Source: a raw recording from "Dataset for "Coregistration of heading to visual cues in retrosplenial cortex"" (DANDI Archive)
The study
The authors use two-photon calcium imaging in awake, head-fixed mice inside a round, air-floated chamber with visual cues on its wall, to ask how retrosplenial cortex aligns the sense of heading with visual landmarks.

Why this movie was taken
It is one of many recordings in the collection, not chosen for what it shows. A motor turns wall and floor around a female mouse (SKKS090, TITL-GCaMP6s, Slc17a7-Cre). The wall pattern of stars and bars repeats every 180 degrees; this is the first rotation block, lit according to the protocol. Excitatory neurons of retrosplenial cortex express GCaMP6s; brightening reports calcium rises from firing. Single grayscale fluorescence panel, 1.09 µm per pixel (about 520 µm across). 150 frames, 0 to 59.6 s, 0.4 s apart, each averaging 4 raw frames (473-1072 of 7550); timing assumes 10 frames/s as in the paper, though the file states about 20. Heading starts at 274 degrees and changes by about 20 degrees/s; full turns end at 18.2, 36.6 and 54.7 s. Cue positions were not recorded. Central crop, sideways motion corrected, lightly smoothed, fixed contrast; focus shifts remain, bleaching is uncorrected, and the view may be rotated or mirrored.

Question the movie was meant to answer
Does the activity of individual neurons vary with heading relative to the chamber and its repeated visual cues, and if so, how?

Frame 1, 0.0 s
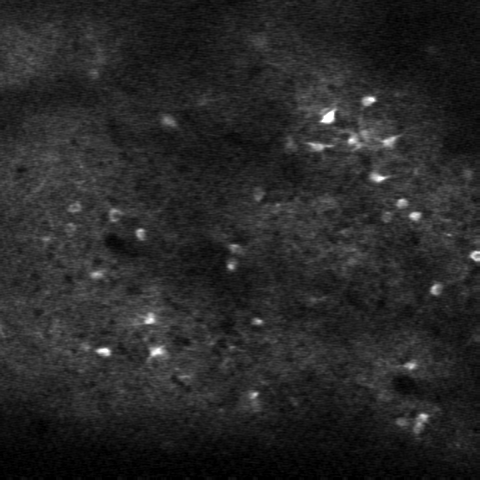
Retrosplenial cortex is thought to reconcile two signals: an internal sense of heading, reaching it largely through the anterior thalamus and related circuits, and landmark information from visual cortex. Here its excitatory neurons carry GCaMP6s, so firing opens calcium channels and the sensor brightens, then fades over a second or more, smearing heading by tens of degrees at this rotation speed. The mouse's head is fixed while wall and floor turn, so its vestibular organs report no head turn and visual motion and cues dominate, along with any stepping on the moving floor. Because the pattern repeats every 180 degrees, a neuron driven only by the cues should fire at two opposite headings, about 9 s apart, whereas one that tells the two halves apart should favour one, about 18 s apart.

At heading 274 degrees, a few dozen cell bodies stand out from dim neuropil, the mesh of dendrites and axons, and dark gaps probably mark blood vessels. Some somata are rings, with sensor excluded from the nucleus; others are filled, and several in the close-up taper into processes. Filled, bright cells may be firing, but could equally express more sensor or be in poor health. One frame cannot separate these; only change with heading will.

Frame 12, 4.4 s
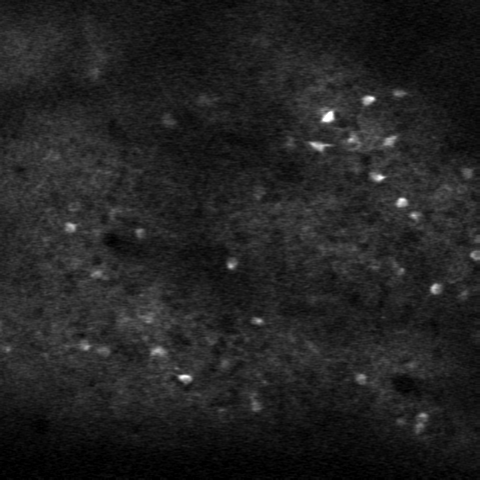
A few retrosplenial neurons probably fire early in this turn, but the imaged depth shifts at the same moment. By 2.0 s, about 40 degrees into the rotation, at least a fifth of the visible cells brighten within 0.4 s, including the star-shaped lower-left neuron, a ring at the right edge and a soma beside the dark gap at lower right. One cell on the left stands out. It began as a dim ring, is filled and nearly five times brighter by 2.4 s, and loses half that signal by 4.4 s, as expected of GCaMP6s as calcium is cleared after spiking. The ring beside it was already visible at the start, so focus alone is a poor explanation there.

A lower cell with a thin process jumps in the same step but has dimmed only slightly by 4.4 s, so firing is less certain. A lower-left neuron that began bright loses about two thirds of its signal by 2.8 s, through calcium clearance or defocus. The brightest upper-right cell sits at the display ceiling, so its constancy says nothing about firing.

One burst cannot show tuning; stepping or arousal could also drive it. Cue-driven firing should recur near 11.5 and 20.6 s, heading-specific firing only near 20.6 s.

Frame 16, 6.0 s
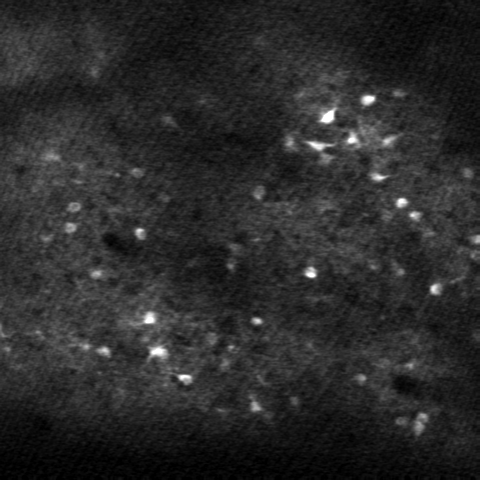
At least one more retrosplenial neuron now fires, as expected if the population divides up the rotation, though chance firing could look the same. By 4.8 s, roughly 95 degrees into the turn, a barely visible cell right of centre appears as a ring, and it brightens until 5.6 s, while most of its neighbours change little. It is the clearest burst here. In the same step the star-shaped lower-left neuron doubles in brightness and stays high, but it was already bright at the start and at 2.0 s, and about a dozen other cells brighten with it, so a return to focus could explain part of its rise. A third, just above the star-shaped cell, climbs from 4.4 s, most steeply between 5.6 and 6.0 s. The earlier lower burster keeps dimming until 5.2 s and the left burster keeps fading, so the changes at 4.8 s are not a uniform brightening.

At 6.0 s many somata and processes sharpen together, suggesting tissue movement in depth, so smaller rises then are doubtful, including the third cell's last step and the lower burster's rebound. If the star-shaped neuron follows the cues, it should fire again near 13.9 and 23 s; if heading-specific, only near 23 s.

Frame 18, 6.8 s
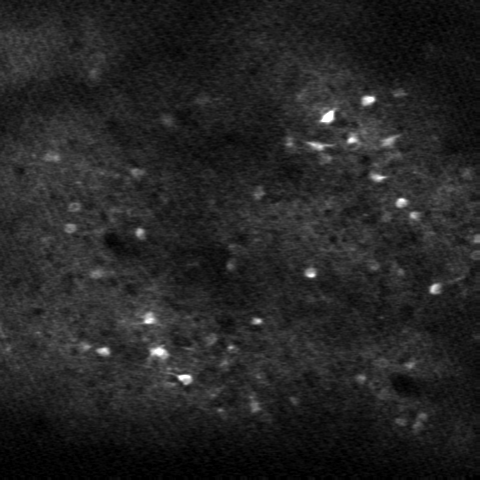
No new strong burst appears in this interval, so retrosplenial firing is mostly carrying on or winding down by about 135 degrees into the turn. The star-shaped neuron has stayed bright for about 2 s, roughly 40 degrees of rotation. That suggests continued spiking, although slow GCaMP6s decay also stretches the signal. The cell right of centre and the one above the star-shaped neuron dim slightly, perhaps as calcium begins to clear.

Several unrelated somata, including a spindle-shaped upper-right neuron and a cluster at lower right, also dim, while thin processes come and go, so tissue movement in depth probably contributes. Against that trend, the lower burster keeps its rebound, and a neuron left of the star-shaped cell brightens modestly. This makes renewed firing in the lower burster somewhat more plausible, but its process also sharpens at 6.4 s, so a focus shift remains possible.

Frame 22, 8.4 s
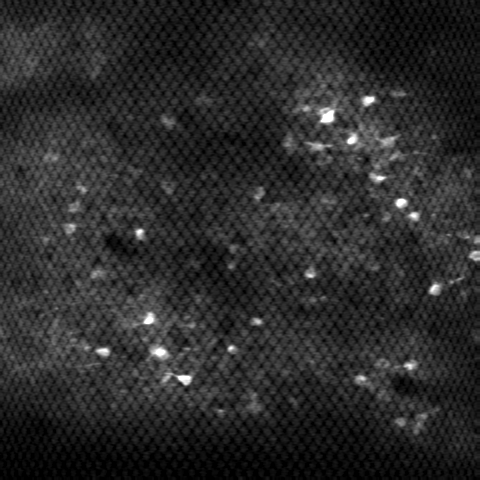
By about 165 degrees into the turn, no retrosplenial neuron shows a burst that stands clear of tissue movement. At 7.6 s the star-shaped neuron, the cell above it, the lower burster and several upper-right somata are all dim; by 8.4 s most are bright again, and the lower burster's process and other fine neurites reappear. Such a shared dip and return fits the brain shifting in depth and back, perhaps as the mouse steps, better than separate calcium signals. This weakens my earlier reading of the lower burster's rebound as renewed firing.

The cell right of centre keeps dimming while others recover, so calcium is probably clearing after its burst near 5 s. A ring-shaped neuron at the right edge and two cells at lower right brighten at 8.4 s, but with the general return, so firing is unproven. The lattice texture is interference, not neuropil activity. The cue pattern begins to repeat near 9 s, when the first real test starts.

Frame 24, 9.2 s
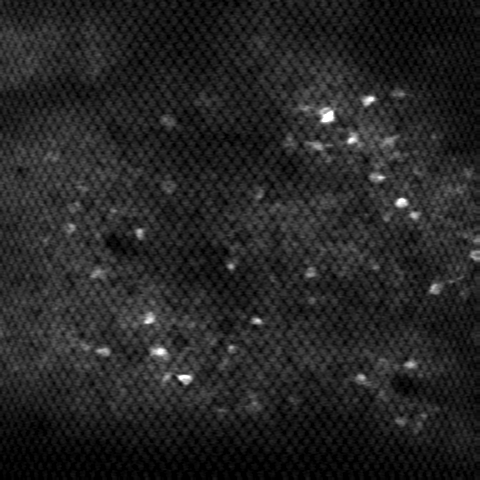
Retrosplenial cortex shows no clear new burst as the rotation reaches the halfway point, near 9.1 s, when heading is opposite its starting value and the mouse should face the same cue pattern again. Most somata dim together by 9.2 s, including the cell above the star-shaped neuron, the cell right of centre and several upper-right neurons, while the lower burster's process and other neurites fade. Because unrelated cells and their fine processes fade in step, the tissue has probably shifted in depth again; calcium clearance may add to the dimming but cannot be separated from it here.

A small soma near the centre brightens against this trend, mainly between 8.4 and 9.2 s. It was brighter still in the first 5 s, and it dimmed at 2.4, 6.0 and 8.4 s, when most other cells brightened. Such an opposite pattern suggests that it lies on the other side of the imaged plane and comes into focus as they leave, so its rise is a poor sign of firing. A faint ring-shaped neuron to its upper left, better defined since 8.4 s, may likewise have come into focus. The first informative repeat is still the early bursters', near 11.5 s.

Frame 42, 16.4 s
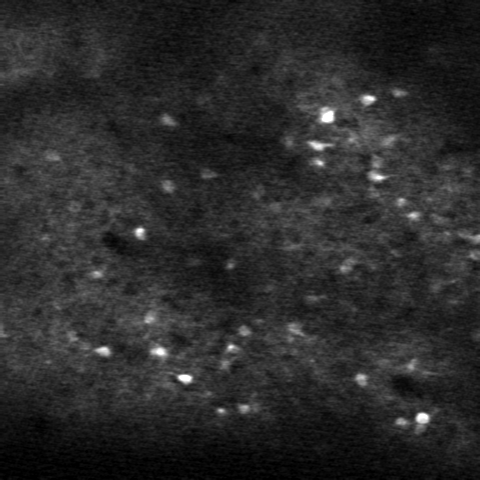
The imaged depth begins a large shift at the end of this interval, about 315 to 325 degrees into the turn, and it complicates the most striking rise so far. A lower-right neuron, barely visible at 15.2 s, is filled and bright by 16.4 s. Its two neighbours more than double as well, the neuron beside the dark gap appears in the last 0.4 s, and about a sixth of the visible cells brighten in that step while a round right-hand cell and others fade. The lower-right neuron outdoes its surroundings, so it may be firing too, but focus is a strong rival. If cues alone drive it, it should fire again near 25 s; if heading, only near 34 s.

The first repeat tests give little support to purely cue-driven firing. Near 11.6 s the left burster shows only a small rise shared with many cells, and the lower burster brightens as its process sharpens. Near 14 s the star-shaped neuron makes no fresh jump and the cell right of centre keeps fading. These absences are weak evidence, because focus varies. The small central soma never developed a larger burst, so its earlier rise was probably focus.

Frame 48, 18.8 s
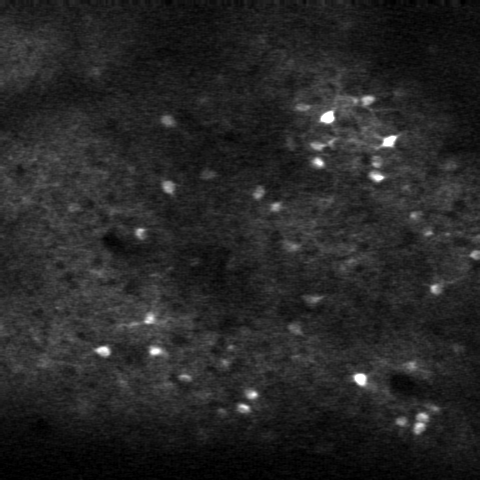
The imaged section of retrosplenial cortex keeps changing as the first full turn closes at 18.2 s, and two neurons rise within that change. The neuron beside the dark gap at lower right goes from almost invisible at 16.0 s to the display ceiling by 16.8 s, about 315 to 330 degrees into the turn, and stays there, so any later fall would be hidden. At 16.4 s the tissue around it looks much as it did at 2.0 s and the neuron is about equally bright, so the first part of its rise needs no firing; the rest may be real. A star-shaped upper-right neuron rises steadily from 16.4 to 18.0 s as its processes sharpen. Cue-driven firing should bring both back near 26 to 27 s; heading-specific firing only near 35 to 36 s.

Depth movement is the strong rival. A right-hand cell with a process reappears by 18.4 s, the round cell above it disappears, and the lower-right neuron that peaked near 16.4 s dims as the soma touching it brightens. If the plane shifts with each turn, focus itself could mimic heading tuning, so a repeat near the same heading will not be enough.

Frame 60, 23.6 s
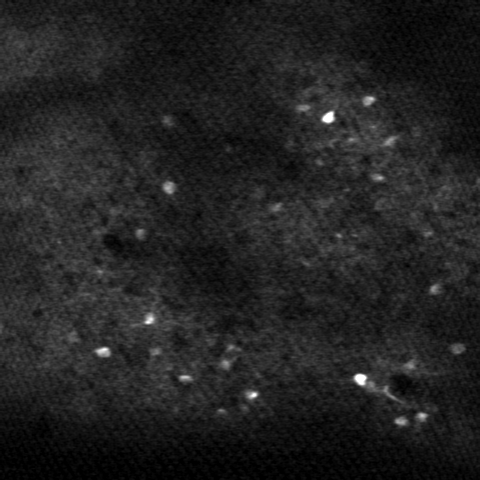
The clearest change is probably a shift in imaged depth, which blunts the first full-turn test of heading tuning. Near 20.8 to 21.2 s, about 50 to 60 degrees into the second turn, a neurite appears beside the dark gap at lower right and persists for about 2 s, lower-left processes sharpen and faint rings emerge at right, while a faint cell right of centre fades. The lower burster jumps at 21.2 s, close to its heading-specific repeat near 20.6 s, but within this shared change, so renewed firing is unproven. The left burster's soma can no longer be made out; it may be silent or out of the plane. The star-shaped lower-left neuron rises briefly at 22.4 s, close to its predicted 23 s, when few other cells brighten, but it then fades by more than half by 23.6 s, which falls short of its earlier sustained jump. Cue-driven firing gains no support.

The star-shaped upper-right neuron fades over several seconds, perhaps as calcium clears, though its neighbours fade too. The lower-right neuron beside the gap stays at the display ceiling until 23.6 s, so its true time course over almost 130 degrees of rotation is hidden; sustained firing, high expression or improved focus could explain it.

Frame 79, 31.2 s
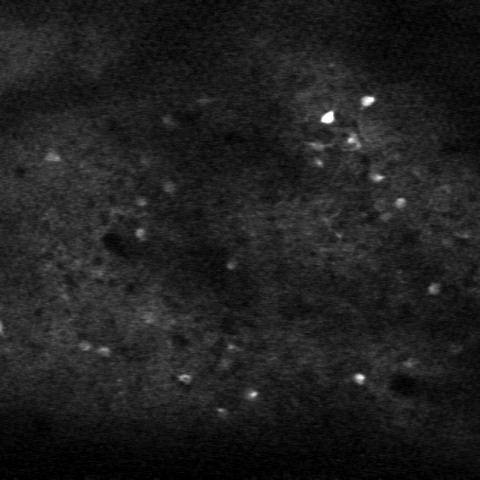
Retrosplenial neurons at upper right light up as the second turn passes halfway, near 27 s, but a shift in depth probably drives much of it. One soma there brightens from 26.0 to 28.8 s and becomes a ring with a process. It is not the star-shaped neuron that rose near 18 s, which lies about 35 µm away and stays dim, so the half-turn repeat predicted for that neuron does not appear. The ring's neighbours emerge too, a soma on the left appears near 26.8 s, and near 30 s a branched cell or dendrite appears and is almost gone by 31.2 s.

Meanwhile the lower-right pair below the dark gap and the neurite beside it vanish, as a tilting or sinking plane would predict. No lower-right neuron surges near 25 s, so cue-driven firing gains nothing there. The bright neuron beside the gap stays at the display ceiling until about 29 s, which hides any half-turn repeat, and is then visibly dimmer, about two thirds of a turn after its rise; that argues against narrow tuning. A rounded left soma also fades from 27.2 s, through calcium clearance or defocus. The heading-specific test at 34 to 36 s remains, but with different cells in view.

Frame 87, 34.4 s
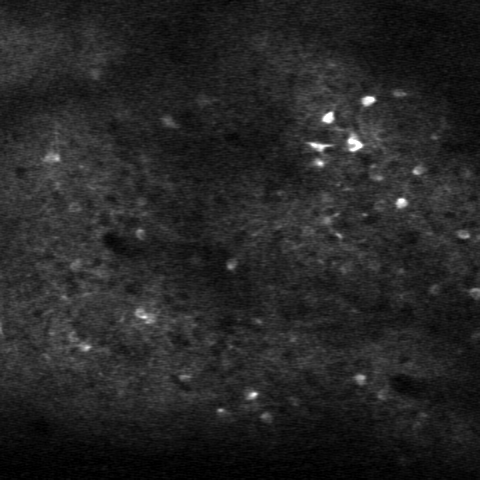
Upper-right retrosplenial neurons brighten in sequence between about 260 and 315 degrees of the second turn, but depth movement probably contributes much of it. The soma with a process rises mainly from 31.6 to 32.8 s and stays bright; the spindle-shaped neuron beside it climbs mostly from 32.8 to 34.4 s. Staggered firing could explain this; the two brightest cells nearby offer no focus check, because both are at or near the display ceiling. The first cell also resolves into a clear ring as it brightens, the spindle's tapering processes sharpen, the branched structure returns from 32.4 s, and a rounded cell farther right fades while rings emerge at the edge. That mixture suggests a changing optical section.

The lower-right neuron that fired near 16.4 s shows no surge around 34 s, so heading-specific firing gains no support. The neuron beside the gap dims. Both absences are weak evidence because that side's focus has changed. The ring's rise precedes the repeat predicted at 35 to 36 s for the star-shaped upper-right neuron, and it is in any case a different cell; the star-shaped neuron is not visible here.

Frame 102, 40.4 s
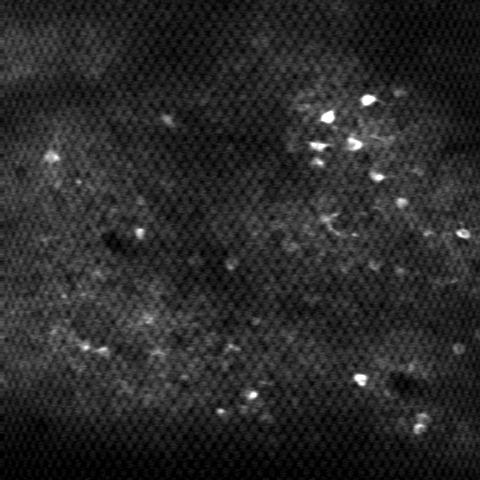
The retrosplenial neuron beside the dark gap at lower right gives the best sign so far of a response repeating once per turn. It doubles in brightness between 34.4 and 35.2 s, about 315 to 335 degrees into the second turn, almost exactly the headings of its first-turn rise, and falls only by about a fifth by 40.0 s. Having dimmed visibly only after about 29 s in between, it could be broadly tuned to heading, so its long bright phase does not exclude tuning as strongly as I implied. An earlier, smaller rise at 2.0 s, about 40 degrees into the first turn, does not fit that timing unless it was focus.

Depth movement remains a rival: the pair below the gap, a lower-left soma and other cells emerge at 35.2 s. But the pair has largely faded again by 36.4 s while this neuron holds, and the tissue around it looks much alike at 32 to 34 s and at 37 to 39 s although the neuron is about one and a half times brighter in the second period. That makes real firing more plausible.

The other gains at 40.4 s, when about a quarter of the visible cells and the branched cell sharpen together, are probably mostly focus. The left burster shows no surge near 39 s, but its soma cannot be made out.

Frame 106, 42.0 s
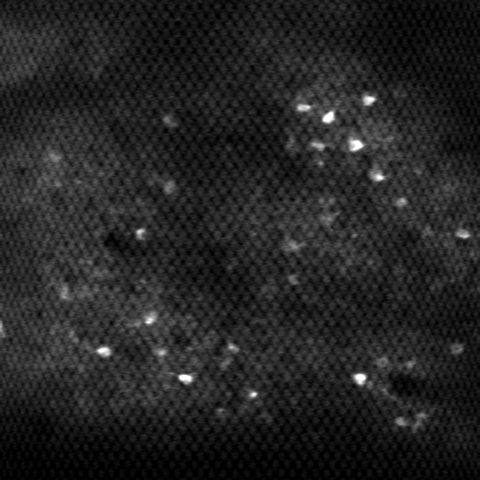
The lower-left retrosplenial neurons brighten together about 85 to 100 degrees into the third turn, but a change in imaged depth probably explains most of it. Between 40.8 and 41.2 s the lower burster, nearly invisible for several seconds, becomes bright with its thin process, the soma above the star-shaped neuron sharpens along with its neurite, and a third fills out while the neurite beside it vanishes. Meanwhile the branched cell fades, an upper-right soma persists as the spindle dims, and the pair below the gap changes outline.

The lower burster's rise comes about 2 s after its heading-specific repeat was due, nearly 45 degrees late, so it is not a clean match. The star-shaped neuron's repeat was due near 41 s; at its site only a small, dim soma appears from 40.4 s, far weaker than at 4.8 s, and it arrives with many other cells, so the match is weak evidence. The neurite beside the gap also returns, as it did about 60 degrees into the second turn, which makes rotation-locked tilt more plausible. The neuron beside the gap stays near the display ceiling throughout, so this shift alone does not extinguish it; that modestly favours sustained firing or high expression.

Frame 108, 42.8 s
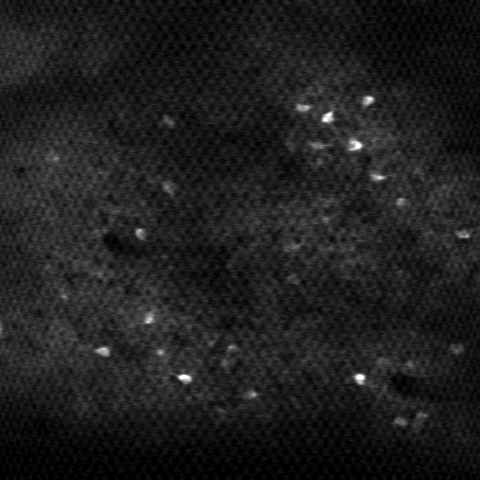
Retrosplenial cortex shows no clear new firing about 105 to 125 degrees into the third turn; the tissue is probably still moving in depth. One of the brightest upper-right neurons changes from a nearly filled soma to an open crescent by 42.4 s, as if the imaged plane now cuts through its sensor-poor nucleus. The soma below it flattens, and the neurite beside the dark gap fades. Such changes of outline within 0.4 s fit a new optical section better than calcium clearance. They also show that a filled soma need not be a firing one.

Many neurons dim together, including most at lower left and a small soma there. Calcium clearance may contribute, but cannot be separated. The lower burster stays bright as its process fades, so its rise near 41 s may include real firing, and the neuron beside the gap also holds, but both are at the display ceiling for much of this time, which could hide a fall. Neither adds a test of heading tuning.

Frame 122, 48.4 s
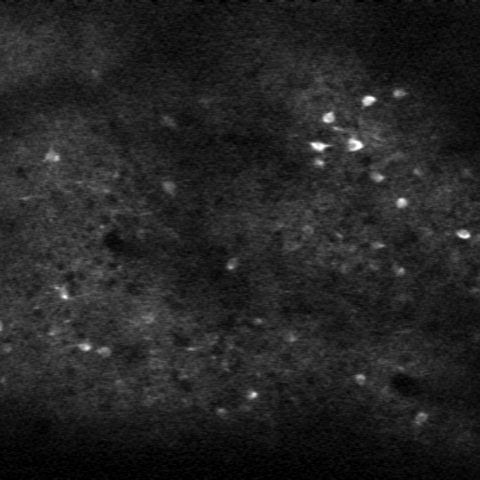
The retrosplenial neuron beside the dark gap at lower right fades as the third turn passes halfway. Apart from a brief recovery at 44.4 s it declines steadily, to about 60 per cent of its 42.8 s brightness by 46.4 s, near 195 degrees, and is a dim ring by 48.4 s. In the second turn it also became dimmer in the latter half. With two similarly timed rises, this fits broad tuning favouring one half of the rotation and not the other, although the cue pattern is the same in both.

Focus remains a strong rival. Most lower-left somata present at 42.8 s, including the lower burster, fade as others emerge there, and upper-right neurons come up as they did after 26 s. A plane tilting once per turn would produce this exchange. The round right-hand soma jumps between 43.6 and 44.4 s, when about a tenth of the visible cells brighten with it, and the spindle strengthens mainly from 46.4 to 47.6 s; either may be firing, but the spindle's tapering ends and the soma below it sharpen too. It is the same spindle that rose to a peak near 35 s, and it is now about 100 degrees early, which argues against simple heading tuning. The gap neuron should rise again near 53 s if it is tuned to heading.

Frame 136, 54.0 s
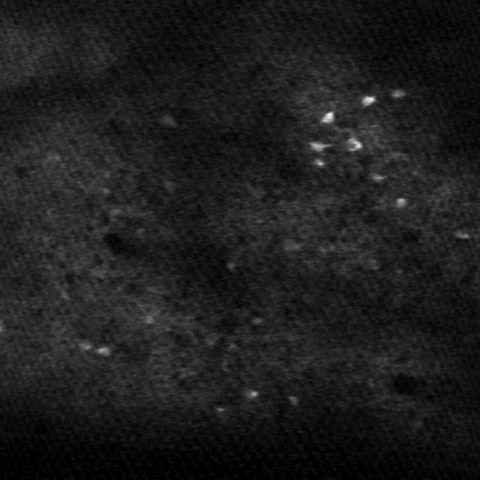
The retrosplenial neuron beside the dark gap fails the third-turn test. It fades from a dim ring at 48.4 s to nearly nothing by 52.0 s, and shows no rise at 53.2 or 54.0 s, about 330 to 345 degrees into the turn. Slower drift in depth could have carried it out of view. Drift is likely, because several left-hand somata fade too, and the tissue around the gap at 52 s no longer looks closely like any earlier view, so the neuron's tuning is unsupported rather than excluded.

A brief shift in depth dominates the middle of the interval. At 52.4 s about a sixth of the visible cells brighten together, and the lower soma of the pair below the gap flashes for a single 0.4 s frame, too short for GCaMP6s; the gap neuron stays dark. At lower left, one neuron of an adjacent pair dims as its partner brightens between 52.0 and 52.8 s. An upper-right soma, dim by 51.2 s, returns as the spindle weakens. Firing may contribute, but such exchanges fit a moving section. The right-edge cell dims and flattens as if leaving focus, apart from a rebound in the same shift, so its fade is unlikely to be calcium clearance alone.

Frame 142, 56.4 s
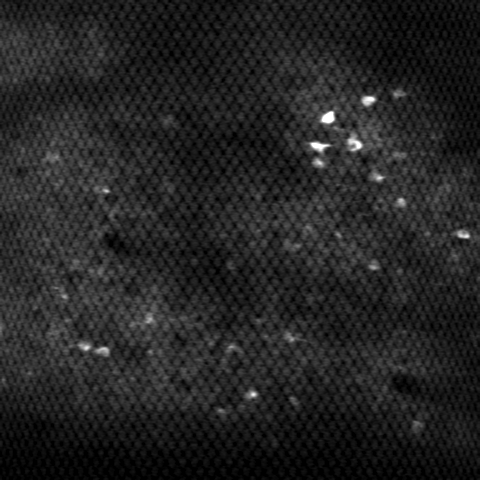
Several upper-right retrosplenial neurons brighten as the third turn closes at 54.7 s, but depth movement probably explains part of this. The spindle rises from 54.4 to 55.6 s and stays bright, perhaps through firing. The crescent-shaped cell jumps between 54.4 and 54.8 s and then holds, as a thin process between it and the soma above sharpens and a long neurite appears beside it. The neurite has faded by 56.4 s, a coming and going that suggests a moving optical section. It is not the branched cell right of centre, which lies about 110 µm away; fainter views of it also came and went near 48 and 51 s, at quite different headings, so movement is not simply a tilt repeating once per turn.

The right-edge neuron rebounds mainly from 55.2 to 56.4 s and fills out, supporting defocus as the cause of its earlier fade. A soma below the dark gap also emerges by 56.4 s, yet the neuron beside the gap stays absent about 30 degrees into the fourth turn, when it was bright in the previous two. That further weakens its heading tuning, although the two may lie at different depths. The left burster's next heading-specific test falls near 57 s, but its soma has not been visible since the first turn.

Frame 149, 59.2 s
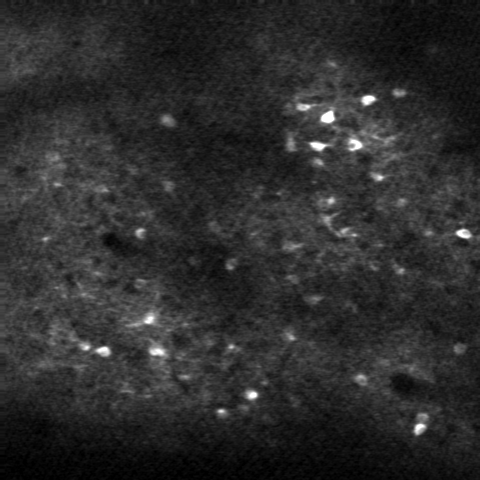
Retrosplenial neurons across the field appear together about 80 to 90 degrees into the fourth turn, most likely because the brain shifts in depth. Between 58.8 and 59.2 s the star-shaped lower-left neuron and the neuron above it, with its process, become bright. Upper-right somata and fine neuropil sharpen in the same step, the branched cell right of centre has returned just before, and the right member of the adjacent lower-left pair, which had faded, is back. More than a quarter of the visible cells brighten within 0.4 s. Such breadth and speed argue against separate calcium signals.

The star-shaped neuron's return falls where a heading-specific repeat was due, close to the heading of its jump at 4.8 s and its faint appearance near 41 s. It could be heading-tuned firing, but so much shared sharpening makes movement likelier, even if slower drift is superimposed. The lower burster, bright near 41 s, is barely visible now, so the two views are not the same section.

The soma below the dark gap brightens from about 57.2 s, before the main shift, so it may also be firing. The neuron beside the gap reappears at 59.2 s as a dim ring, so defocus had probably hidden it. The left burster shows no surge near 57 s, though its soma cannot be made out.

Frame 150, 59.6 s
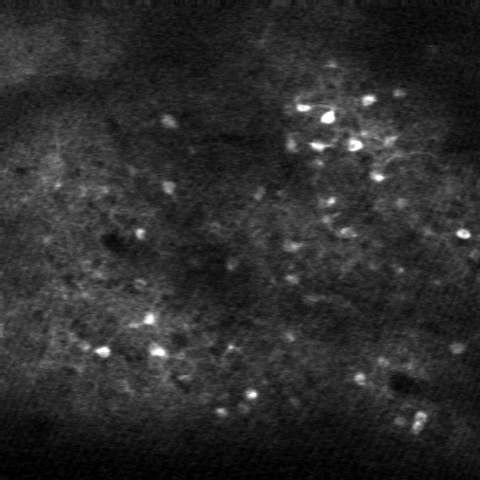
The retrosplenial neurons end the movie as a slightly different optical section, about 95 degrees into the fourth turn, with no burst that stands clear of tissue movement. In the pair below the dark gap, the lower soma loses half its brightness within 0.4 s as its partner brightens and a faint third soma reappears beside them. That fall is fast for GCaMP6s, which weakens my suggestion that the lower cell's rise was firing. Right of centre, the branched process fades from around its soma, while a long, thin neurite emerges at upper right.

The neuron beside the gap brightens further at its old position, and a fainter soma appears closer to the gap. The surrounding tissue now looks broadly like 41 s, when this neuron was near the display ceiling, so it is dimmer for a similar view; lower calcium, bleaching or a small depth difference could explain that.

Over three turns, some neurons probably fired, but none shown here repeated reliably by heading or by cue. Testing tuning would need more rotations, depth-matched cells and ideally a calcium-insensitive reference marker; its absence here is not evidence against it.

